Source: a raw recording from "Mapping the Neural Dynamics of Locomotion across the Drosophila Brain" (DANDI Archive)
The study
The authors image the whole brain of head-fixed adult female Drosophila for 30 min by volumetric two-photon microscopy while the fly walks or rests on a tracked ball, and ask where activity relates to starting to walk, forward speed and turning.

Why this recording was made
It is one of many flies filmed during spontaneous behaviour, with no stimulus; it may be uneventful. All neurons express GCaMP6f (nSyb-Gal4; brighter means more calcium); the genotype also carries myr::tdTomato. Dorsal is up, optic lobes at the sides; the picture may be mirrored. Top left: raw fluorescence averaged through depth, not motion corrected (1.97 µm per pixel, this panel only). Other panels: motion-corrected, high-pass filtered, z-scored, atlas-aligned activity in anterior (top right), middle (bottom left) and posterior (bottom right) slabs, smoothed in space and over 3 frames. Single neurons are not resolved; fine mottling is photon noise. The clip has 152 volumes, about 0.53 s apart (0 to 80.33 s), from a stretch with much ball movement. Ball tracking (2 s means) shows intermittent walking and turning until about 64 s, then almost none apart from a slight movement at 68-70 s.

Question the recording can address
Does calcium activity in any part of the brain vary with walking, turning or rest, and if so where and when?

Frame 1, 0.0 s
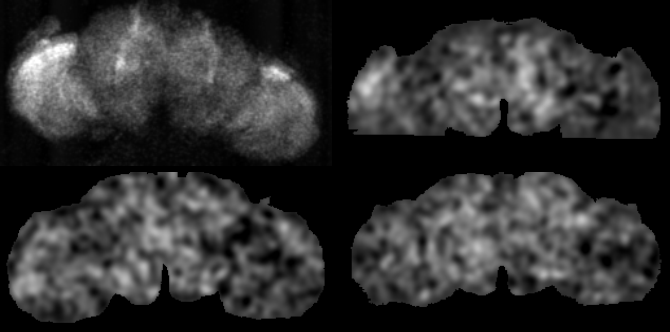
The fly's central brain sits between two optic lobes, with the oesophageal opening notching its ventral midline. Visual signals enter through the optic lobes. The central neuropils combine them with internal state, and descending neurons carry commands to leg circuits in the nerve cord, which is outside this view. Ascending neurons report movement back. Spiking and synaptic input raise calcium, which GCaMP6f reports in all neurons with a decay of a fraction of a second or more, so brief bouts blur together. In other fly recordings, walking raises activity across much of the brain, while turning adds smaller left-right differences in particular regions (PMC6395010, PMC10168698). This recording asks whether that happens here as walking gives way to rest.

At the start, the fly is moving (about 1 mm/s forward, turning at 27 degrees/s, averaged over 0-2 s), and the central brain is already raised in all three slabs on both sides, patchily because of noise. One optic lobe also lies well above its average, with a raised anterior lateral patch, while the opposite lobe sits nearer its own average and keeps dark areas. That asymmetry could reflect self-motion or visual input, but one noisy frame cannot decide. Raw fluorescence is strongest in the optic lobes and in paired streaks, probably mushroom body vertical lobes; expression and optical access contribute to this, so it is not a map of activity.

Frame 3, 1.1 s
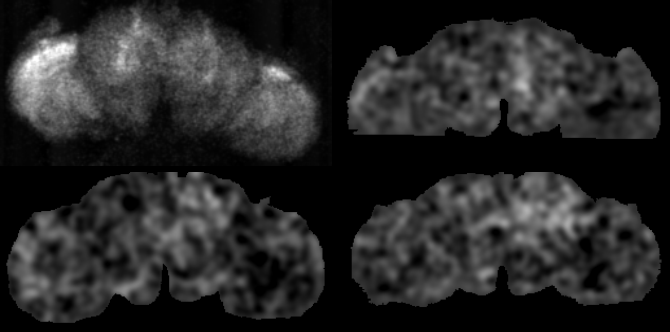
Calcium falls across much of the brain within about a second, but unevenly. The anterior lateral patch in one optic lobe fades, and the central brain on that side dims in all three slabs. The opposite dorsal central brain holds up better, most clearly in the posterior slab, probably in the superior protocerebrum, and a strip beside the anterior midline also stays raised. The optic lobe on this more active side dims further below average, so the central imbalance is not simply a copy of the optic-lobe one.

A fall this fast fits GCaMP6f decaying after neurons reduce their firing, perhaps as a walking bout weakens. The left-right difference could accompany a turn, but the ball record gives turning speed without direction, so it cannot say which way. The raw, unregistered fluorescence dims over the same second while the brain moves sideways or vertically by less than 1 µm, so alignment errors in that plane are unlikely to explain the fall; a shift in depth would not show. The imbalance needs to recur with turning before it means much.

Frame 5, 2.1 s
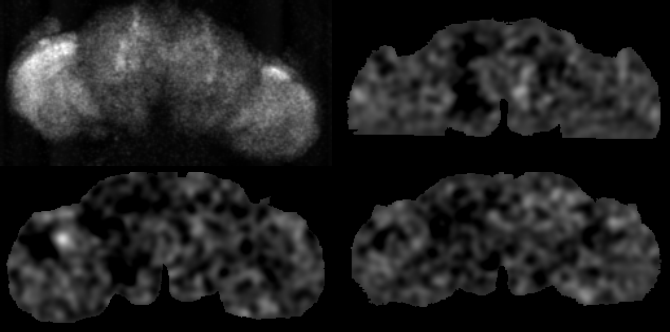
Calcium keeps draining from the central brain, which now averages lower than both optic lobes. The side that dimmed first falls furthest, with broad below-average areas in its anterior and middle slabs. The opposite posterior dorsal region loses some of its rise but more slowly, so the imbalance widens there: both posterior dorsal regions started nearly equal, and one is now well below average while the other is still slightly above. This decline over two volumes fits GCaMP6f decay after reduced firing, probably as the walking bout weakens. The difference between the sides may therefore reflect circuits on one side keeping their drive longer, not only a difference while moving. The strip beside the anterior midline narrows but persists, so neurons there may still be active.

The optic lobes do not follow this fall to the same depth. The previously low lobe drifts back toward its average, making the two lobes more alike. In the other lobe, a compact dorsal spot in the middle slab builds beside a dark patch. It could be local visual activity, but such a bright-dark pair is also what a residual tissue shift produces, so I would not link it to behaviour yet.

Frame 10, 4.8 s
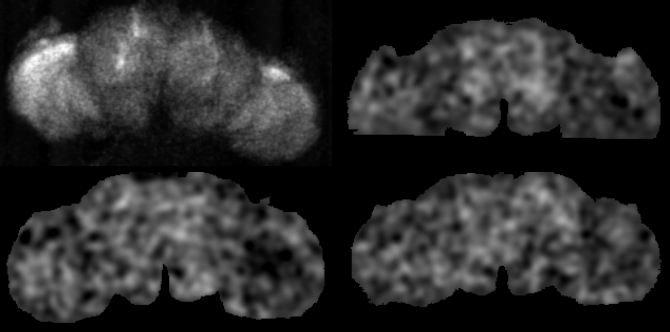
The central brain switches from falling to rising calcium, and the rise spans both hemispheres. The low side stays depressed until about 3.2 s, then fills in over roughly 1.5 s, leaving the anterior, middle and posterior central neuropils all above their earlier level. The left-right imbalance disappears mainly because the depressed side catches up, while the anterior midline strip merges into a broader active zone. The ball shows why: turning averages only 6 degrees/s and forward speed 0.3 mm/s over 2-4 s, then 88 degrees/s and 2.5 mm/s over 4-6 s. The shared rise thus coincides with a strong walking bout, although 2 s means cannot say whether neurons or legs start first.

The optic lobes do not join equally. The lobe on the formerly more active side stays near its average in the middle slab while the opposite lobe climbs with the central brain, so this is not a uniform brightness change. The compact spot in that climbing lobe fades by 3.2 s, though its dark neighbour lasts longer. The raw, unregistered fluorescence of the central brain rises too, so the change is not made by filtering or registration alone.

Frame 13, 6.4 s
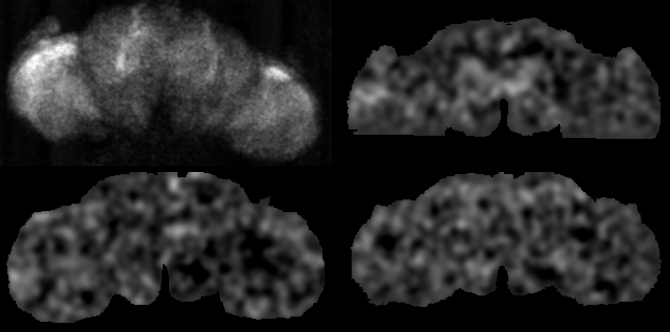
The central brain's shared rise is brief: it holds until about 5.3 s, then calcium drains from most of both hemispheres over the next second. The ball slows in step, from 88 degrees/s over 4-6 s to 5 degrees/s with no forward movement over 6-8 s, so the fall marks the end of a walking bout followed by GCaMP6f decay. As the broad activity fades, midline neuropils keep theirs. In the anterior slab, a strong focus appears at 5.3 s just above and beside the oesophageal opening, on the formerly more active side, then weakens into a fainter band spanning both sides by 6.4 s. In the middle slab, a compact midline patch above the opening persists throughout, so it is less likely to be photon noise.

These sites may include the lateral accessory lobes and central complex, which in other fly work help steer. The fly was turning fast in this bout, but the record does not give the direction, so a steering signal is plausible and unproven. The ventral central brain on that same side falls deepest in the middle slab, beside an optic lobe a little below average, while the opposite lobe's anterior lateral patch stays raised.

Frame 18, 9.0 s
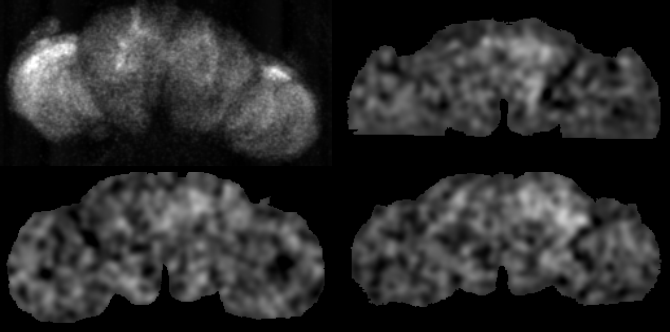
The central brain reaches a second trough and then climbs again, this time with one hemisphere leading. Calcium keeps falling until about 7.4 s, when even the anterior midline band has faded and dorsal neuropils on both sides are low. From 8.0 s it rises, first near the midline and beside the oesophageal opening, then by 9.0 s across the dorsal central brain of the formerly more active side in all three slabs. The posterior rise there is strongest, reaching the lateral protocerebrum. The other hemisphere recovers more weakly.

The trough falls while the ball is almost still (5 degrees/s over 6-8 s), and the rise belongs to the next bout (59 degrees/s and 1.4 mm/s over 8-10 s), so activity spread across depth accompanies walking for a second time. The stronger side is the one favoured at 1.1 s, so the imbalance recurs; a turn bias is possible, but turning speed without direction cannot show it. That hemisphere also brightens in the raw view, yet a dark strip borders its lateral edge in the anterior slab, so tissue displacement may exaggerate the difference. Both optic lobes rise modestly as well, to slightly above average in the middle slab.

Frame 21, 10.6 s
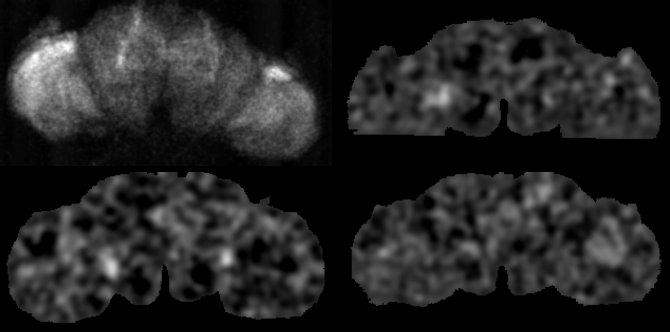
The second central rise ends as the fly stops, and broad activity gives way to a few compact sites. Calcium holds through 9.6 s in the dorsal brain of the leading hemisphere, then drains in all three slabs over the next second, lingering longest in its posterior dorsal region. The ball is still over 10-12 s (3 degrees/s, no forward movement), so this is withdrawal of movement-related drive followed by GCaMP6f decay.

As it fades, neuropils at the lateral edges of the central brain rise. In the middle slab, one spot on each side strengthens from about 9.6 s and both peak by 10.6 s; in the anterior slab, a focus grows only on the less active side. They probably lie in the ventrolateral protocerebrum, which receives visual and mechanosensory input. The ventral brain beside the oesophagus falls below average on both sides, and the whole brain is displaced vertically by about 2 µm at 10.6 s, so movement could create this paired pattern; smoothing also makes adjacent volumes weak confirmation.

A local patch in the posterior optic lobe on the formerly leading side stands out too, perhaps in the lobula plate, although that lobe as a whole is not rising.

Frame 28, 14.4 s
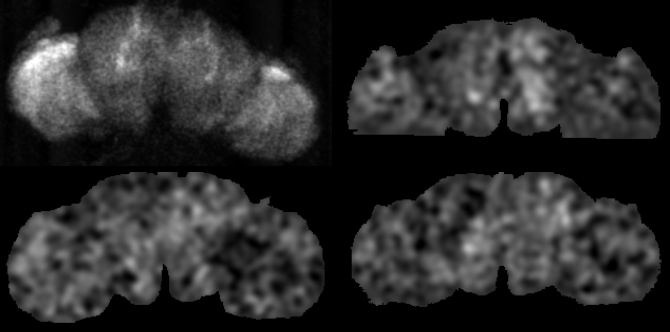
The central brain falls into a third trough, then rises again with the same hemisphere leading. The paired lateral spots and the posterior optic-lobe patch fade by 12.8 s, when most of the brain is low except the dorsal midline of the middle slab. From 13.3 s, calcium climbs beside the midline. By 13.8 s it spreads through the leading hemisphere's middle and posterior dorsal neuropils, and by 14.4 s it is strong in the anterior slab beside and above the oesophageal opening, with a smaller focus opposite.

The trough follows the pause in ball movement, and the rise accompanies its return (36 degrees/s over 12-14 s, 79 degrees/s and 2.0 mm/s over 14-16 s), so recruitment within about 1 s across depth again goes with walking. The recurring imbalance makes a turn-related component possible, though turn direction is unknown. The middle-slab optic lobe on the leading side rises only about half as much as the opposite lobe and keeps its dark areas, again arguing against uniform brightening.

On the less active side, one compact posterior site glows until 11.7 s, dims, then returns in place at 13.8 s. It may lie near the posterior slope, where many descending neurons receive input.

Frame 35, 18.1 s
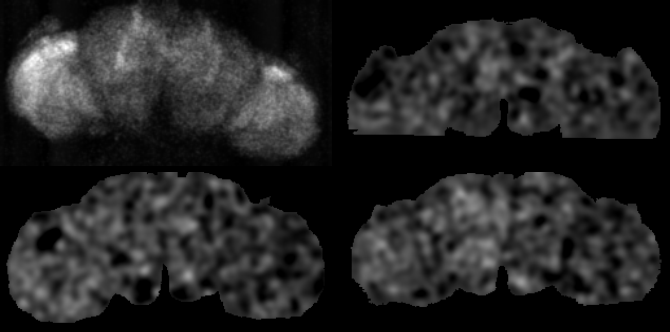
The central brain reaches its strongest shared activation so far, then loses about half of it within 1.5 s. At 14.9 s, foci flank the anterior midline above the oesophageal opening, and a middle-slab midline patch peaks at 15.4 s. They may be the lateral accessory lobes and central complex, where earlier activity also lingered. Posterior dorsal neuropils fill in on both sides, so the hemispheric lead disappears, although the leading side's anterior focus outlasts its partner.

Ventral neuropils flanking the oesophagus join on both sides by 15.4 s. Probably in the gnathal ganglia, they could carry leg-related signals. The peak falls in a vigorous bout (79 degrees/s and 2.0 mm/s over 14-16 s). Over 16-18 s forward speed drops to 0.4 mm/s while turning continues at 64 degrees/s, so the partial fall may track the loss of forward walking more than turning.

By 18.1 s the centre is back near its average. The leading anterior focus becomes a persistent dark spot, which high-pass filtering or tissue displacement could produce. The posterior imbalance reverses, with the previously less active hemisphere and its optic lobe higher, possibly because its neurons keep firing longer as the bout ends.

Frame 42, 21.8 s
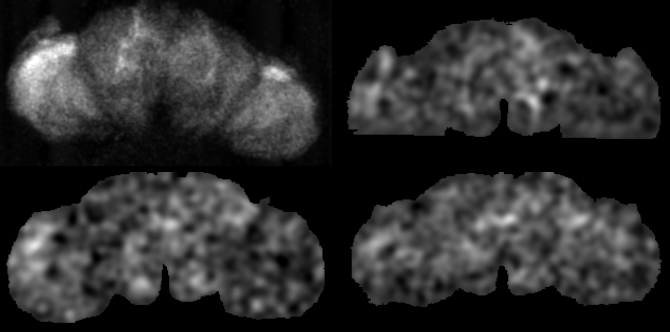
The central brain sinks into a fourth trough, then re-engages on both sides within about 1.5 s. The ball stops over 18-20 s (4 degrees/s, no forward movement) and resumes over 20-22 s (45 degrees/s, 1.0 mm/s), matching the trough and rise. The reversed posterior imbalance lasts until about 20.2 s, mainly because the formerly leading hemisphere's dorsal neuropils fall so low. It is large while the fly hardly moves, so it cannot simply report a turn in progress. From 20.7 s that side fills in, and by 21.3 s activity spans both hemispheres in all three slabs.

By 21.8 s, a curved focus beside the oesophageal opening returns on the usual leading side in the anterior slab, where a dark spot had persisted. A bright-dark border there leaves tissue displacement possible. Midline patches strengthen in the middle and posterior slabs, the posterior one as a transverse band, perhaps central complex. Ventral neuropils flanking the oesophagus also rise, as in the previous peak, so this combination recurs with walking.

The opposite optic lobe brightens from its lateral edge inward while the leading side's middle-slab lobe only regains its average. That could reflect self-generated visual motion or a walking-state signal, but its formerly dark patches make displacement a competing explanation.

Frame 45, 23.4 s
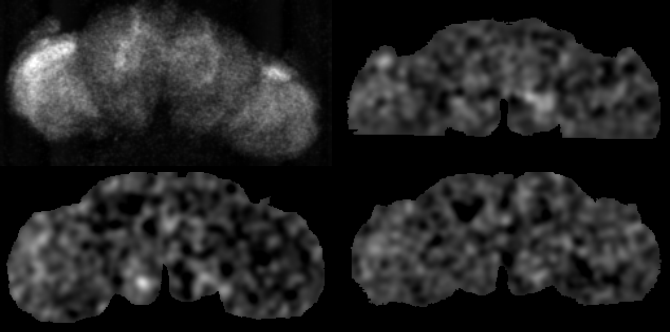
The central brain's fourth rise collapses from dorsal to ventral, leaving activity around the oesophagus. At 22.3 s calcium is still broad, and the middle-slab midline patch and posterior transverse band, perhaps central complex, stay strong. By 23.4 s both have faded, and dorsal neuropils fall below average. The deepest loss is a posterior dorsal pocket on the less active side, with a weaker counterpart opposite, possibly in the mushroom body calyces or neighbouring protocerebrum.

Two sites outlast this fall: the anterior focus on the usual leading side, which is strongest at 22.3-22.9 s and spreads ventrally, and a compact ventral site in the opposite middle slab, probably gnathal ganglia. The anterior focus strengthens as its dark neighbour disappears, which weakens the displacement explanation without excluding it. The fly has not stopped: over 22-24 s it slows to 0.4 mm/s but still turns at 34 degrees/s. The broad activity therefore falls with forward walking, while local drive near the oesophagus continues as the legs keep turning the ball. Steering or leg signals could explain that, but so could proboscis movement, which these ventral circuits also control and which can itself shift the brain.

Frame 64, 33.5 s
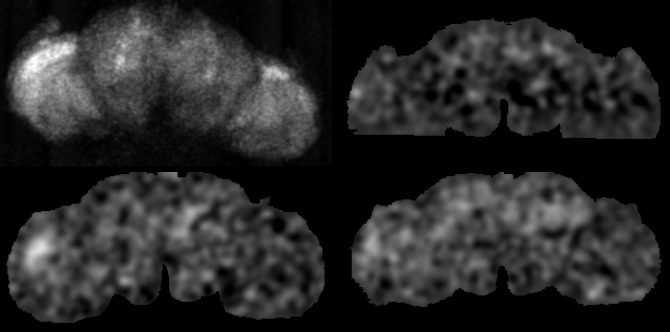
The central brain completes its fifth trough and re-engages twice, while one optic lobe stays raised throughout. Drive around the oesophagus outlasts the broad fall: at 25.0 s the anterior focus on the usual leading side is compact and strong, and ventral middle-slab activity has switched to that side. Meanwhile the ball still turns at 36 degrees/s with slight backward drift, so turning without forward walking does not raise the whole brain here. By 26.6 s, as movement nearly ceases, only a thin band across the midline remains. Both hemispheres have filled in by 28.7 s as walking resumes (35 then 71 degrees/s), weaken by 31.9 s, then recover by 33.5 s, most clearly in posterior dorsal neuropils. This last rise lacks the anterior focus on its usual side, so the two need not share a source.

In the opposite optic lobe, a lateral middle-slab patch is present by 28.7 s, is broadest near 31.4 s as an arc, weakens with the centre at 32.5-33.0 s, and persists at 33.5 s. It thus carries the fast changes of the central brain on top of a sustained rise of its own. It may be medulla neurons responding to self-generated visual motion or a walking-state signal; its dark neighbours keep displacement plausible.

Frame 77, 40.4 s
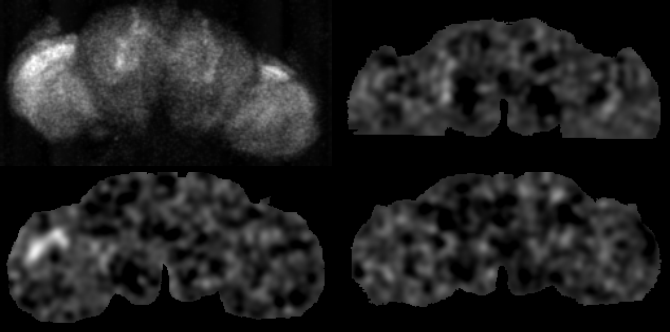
The central brain goes through another fall, a brief recovery and a deeper trough, in step with the ball. Calcium is broad at 34.6 s but higher in the usually less active hemisphere, including its site beside the oesophagus, and drops by 35.6 s while the fly slows (14 degrees/s, drifting backward). It returns by 37.2 s with the middle-slab midline patch, perhaps central complex, during a bout at 81 degrees/s and 1.5 mm/s. From 38.3 s it drains from all slabs as turning falls to 17 degrees/s over 38-40 s, so this is withdrawal of walking drive.

By 40.4 s the anterior sites flanking the oesophageal opening, active in earlier peaks, are paired dark pockets. I suggested lateral accessory lobes, but antennal lobes are equally plausible at this depth. Bright strips lateral to both pockets mean displacement or filtering could deepen them.

The optic-lobe patch strengthens around 37-38 s with the central rise, then extends toward the brain as an arc. It stays far above average through the central dips for over 10 s, which needs sustained drive, not slow GCaMP6f decay, yet it also dips at 35 s and weakens after 39.4 s. Its neurons probably receive the shared walking signal plus a slower local one.

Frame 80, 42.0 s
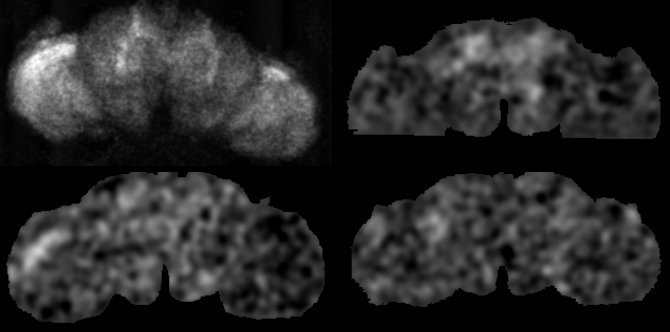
The central brain leaves this trough within about a second, and the anterior and middle slabs lead. At 41.0 s calcium is still low, with the posterior dorsal neuropils on the less active side at their deepest. By 41.5 s the anterior midline and the middle slab around the oesophagus fill in, while that posterior dorsal region stays low until 42.0 s. The fly is moving forward again (0.9 mm/s over 40-42 s, with little turning), so this order fits walking-related drive spreading across the brain, although depth-by-depth scanning and temporal smoothing make a half-second lag uncertain.

By 42.0 s anterior dorsal neuropils are strongly active on both sides of the midline, perhaps the superior medial protocerebrum and mushroom body vertical lobes. The compact focus beside the oesophagus stands out on the usual leading side, with a fainter rise opposite, so the local asymmetry recurs within a bilateral rise. The paired dark pockets and their bright lateral strips vanish together, suggesting that displacement contributed to both.

The optic-lobe patch weakens to 41.5 s and recovers as the central brain does, while the opposite middle-slab lobe stays low.

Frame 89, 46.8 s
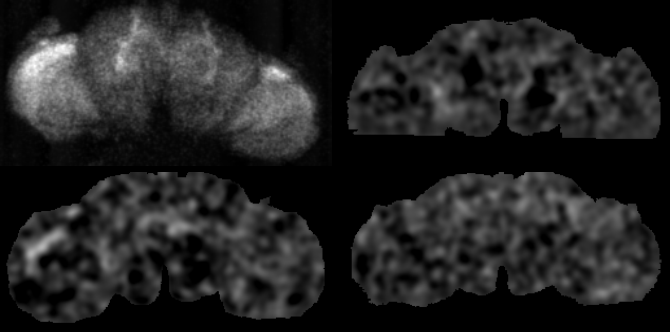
The central brain's rise lasts only until about 42.6 s, when both hemispheres and the usual anterior focus beside the oesophagus are active, then drains from most neuropils over the next second. The posterior dorsal region on the less active side, late to join, is also among the last to fade, by 44.7 s. The brain then stays low for about 2 s. The ball explains this: turning averages 37 degrees/s over 42-44 s, then 14 and 3 degrees/s with no forward movement, so the fly has paused.

The optic-lobe patch peaks at 43.1 s and stays high until 44.2 s, about 1 s after the centre has fallen, then loses nearly half its signal by 45.2 s and is weak and ring-shaped by 45.8 s. Its neurons therefore reduce their firing with the pause, later than the central brain, while the opposite lobe recovers from its dark state.

By 46.8 s the patch returns faintly in place, and an arched band, possibly central complex, appears above the oesophagus although the ball is still. Dark pockets form beneath both, and the paired anterior pockets reappear. This joint change suggests displacement contributes, perhaps in depth, which the averaged raw view would hide.

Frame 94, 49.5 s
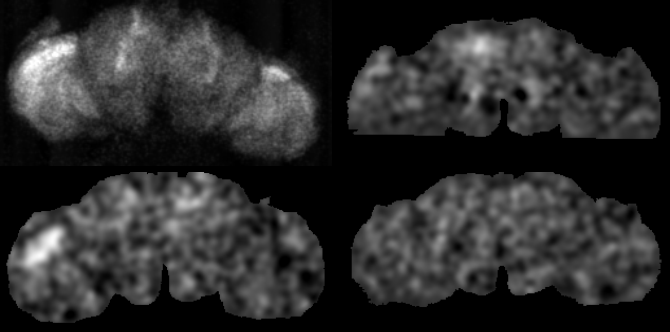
The central brain reaches the bottom of this trough while the fly is still (3 degrees/s over 46-48 s), then re-engages from its dorsal side as walking resumes (37 degrees/s and 0.7 mm/s over 48-50 s). The arched midline band fades by 47.9 s, too brief to support a sustained central-complex signal, while the ventral neuropils flanking the oesophagus stay low. From 48.4 s the deep pockets largely fill. By 48.9 s calcium rises in dorsal neuropils on both sides of the middle slab, and an anterior dorsal focus grows through 49.5 s on the usually less active side. It probably lies in the superior medial protocerebrum or a mushroom body vertical lobe. The posterior slab recovers evenly, and by 49.5 s the sites beside the oesophagus are rising on both sides, each next to a remaining dark spot. The usual circuits are thus being recruited, with the dorsal brain leading.

The optic-lobe patch shrinks to its inner end, then broadens and strengthens after 48.4 s, together with the central brain. Its dark neighbours now fill as it grows, which favours real activity over displacement alone. Rising at the same time as walking, it need not have a separate drive.

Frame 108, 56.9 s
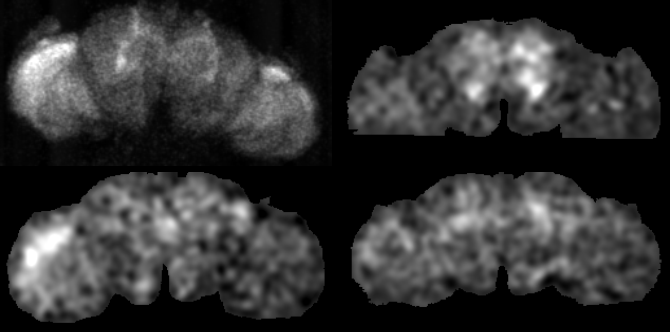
The central brain rises and falls three times, with the sites flanking the oesophageal opening swinging hardest. The rise begun dorsally reaches both sites and the middle-slab midline by 50.5 s, in the stretch with the fastest forward walking so far (3.4 mm/s over 50-52 s). By 52.7 s both sites are deep dark pockets and the ventral middle slab is low. Medial activity returns at 54.3 s and drops by 55.9 s, sparing a compact focus on the usual leading side. At 56.9 s both anterior sites and the dorsal neuropils above them are strongly active, joined by paired posterior dorsal patches, during another strong bout (2.3 mm/s, 51 degrees/s).

The ball keeps turning throughout (41-68 degrees/s in every 2 s mean), but forward speed drops to 0.8 and 0.2 mm/s between the two fast stretches. The largest central peaks fall in those stretches, so recruitment may scale with forward drive; steps within a 2 s mean cannot be resolved. The surviving one-sided focus is perhaps turn-related. The pockets could be reduced firing or tissue shifting in depth, which the averaged raw view would hide.

The optic-lobe patch dips with the centre at 53.2 s and brightens with it at 54.3 and 56.9 s, but stays far above average between peaks, as expected of shared walking drive plus a sustained local signal.

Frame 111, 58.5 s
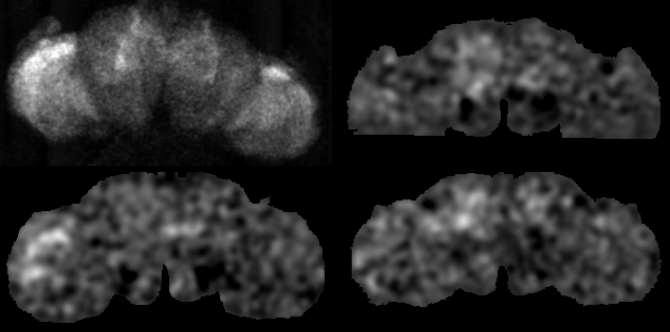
The central brain's shared activation breaks up over about 1.5 s, from anterior ventral to posterior dorsal, as the fly stops (51 degrees/s and 2.3 mm/s over 56-58 s, then 2 degrees/s and no forward movement over 58-60 s). The anterior dorsal neuropils are already falling at 57.5 s, while posterior dorsal neuropils are still rising on both sides, so the decline is not one uniform dimming. By 58.0 s the usually less active hemisphere keeps both the stronger posterior dorsal activity and the anterior focus beside the oesophagus, which fades more slowly than its partner. This reversed lead persists after the ball has stopped, so it is not a signal of a turn in progress. It could be firing that outlasts the bout on one side, perhaps an after-effect of the last turn or preparation for the next.

Sharp dark pockets open just below the anterior foci and in the ventral middle slab, larger on the usual leading side. GCaMP6f decay alone would not carve such edges, so tissue displacement probably contributes. A transverse midline band, perhaps central complex, stands out as its surroundings fall. The optic-lobe patch weakens and splits together with the centre, consistent with a walking-linked drive.

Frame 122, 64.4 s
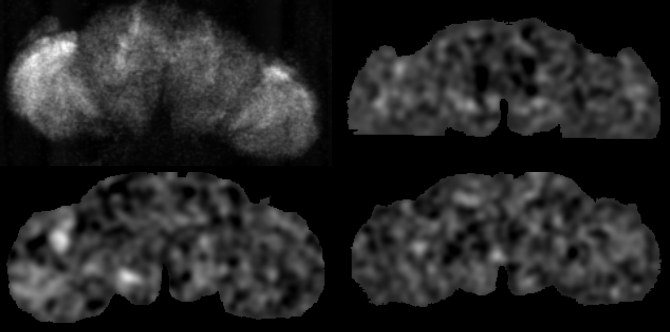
The central brain re-engages once more, holds for about 3 s, then sinks as walking ends (56 degrees/s over 60-62 s, 23 degrees/s over 62-64 s, 1 degree/s afterwards). The pockets flanking the oesophagus fill by 60.6 s, and an anterior focus returns on the usual leading side while a posterior dorsal focus still peaks opposite. The posterior hemispheres draw level around 61.2-61.7 s, then the usually less active side leads again. Both anterior foci weaken after 61.7 s, but the centre stays above average until 63.3 s, most strongly in the posterior slab.

The optic-lobe patch and much of its lobe stay bright through 63.3 s, alongside this central activity, and fall with it: by 64.4 s the patch has lost more than half its signal and shrunk inward. That shared ending ties it to walking more than to a separate visual drive.

At 64.4 s anterior dorsal neuropils are dark on both sides of the midline. A ventral middle-slab site on the less active side, perhaps gnathal, does the opposite: raised since about 60.6 s, it is at its strongest now. Circuits there outlast the bout, possibly for feeding or grooming movements, though a postural brain shift may contribute. Rest itself must persist before I call this a quiet state.

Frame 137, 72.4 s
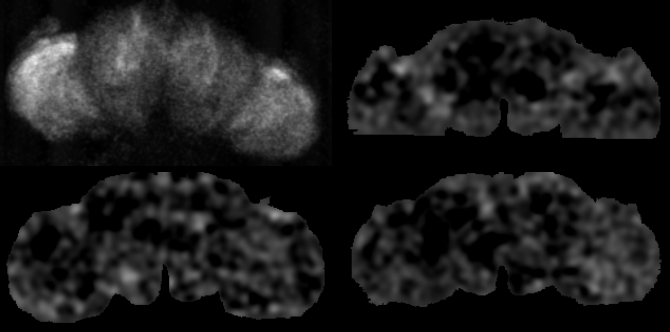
The central brain settles into a low state that now outlasts the earlier troughs of a few seconds, as expected once walking-related drive is withdrawn (about 1 degree/s, no forward movement). From 66.0 s no broad rise returns, and calcium sinks below the level of the brief pauses between bouts. By 72.4 s it is well below average in anterior dorsal neuropils and in the middle and posterior central brain of both hemispheres. GCaMP6f decay is too fast to explain an 8 s trend, so firing is probably lower, although a changed resting posture could deepen the dark pockets.

Rest does not silence everything. Ventral middle-slab foci, perhaps gnathal, flank the oesophagus at 67.0-68.1 s; the one on the less active side stays strong to the end. Feeding or grooming circuits are plausible, and in other flies grooming raises activity only locally (PMC6395010). The slight ball movement at 68-70 s (7 degrees/s) brings only a small response: the middle-slab midline climbs from far below average to about average at 69.7 s, with a weak return in the optic lobe.

The optic-lobe patch is essentially gone by 67.0 s, about 3 s after walking stops, so its activity ends with locomotion, perhaps through self-generated visual motion or a walking-state signal.

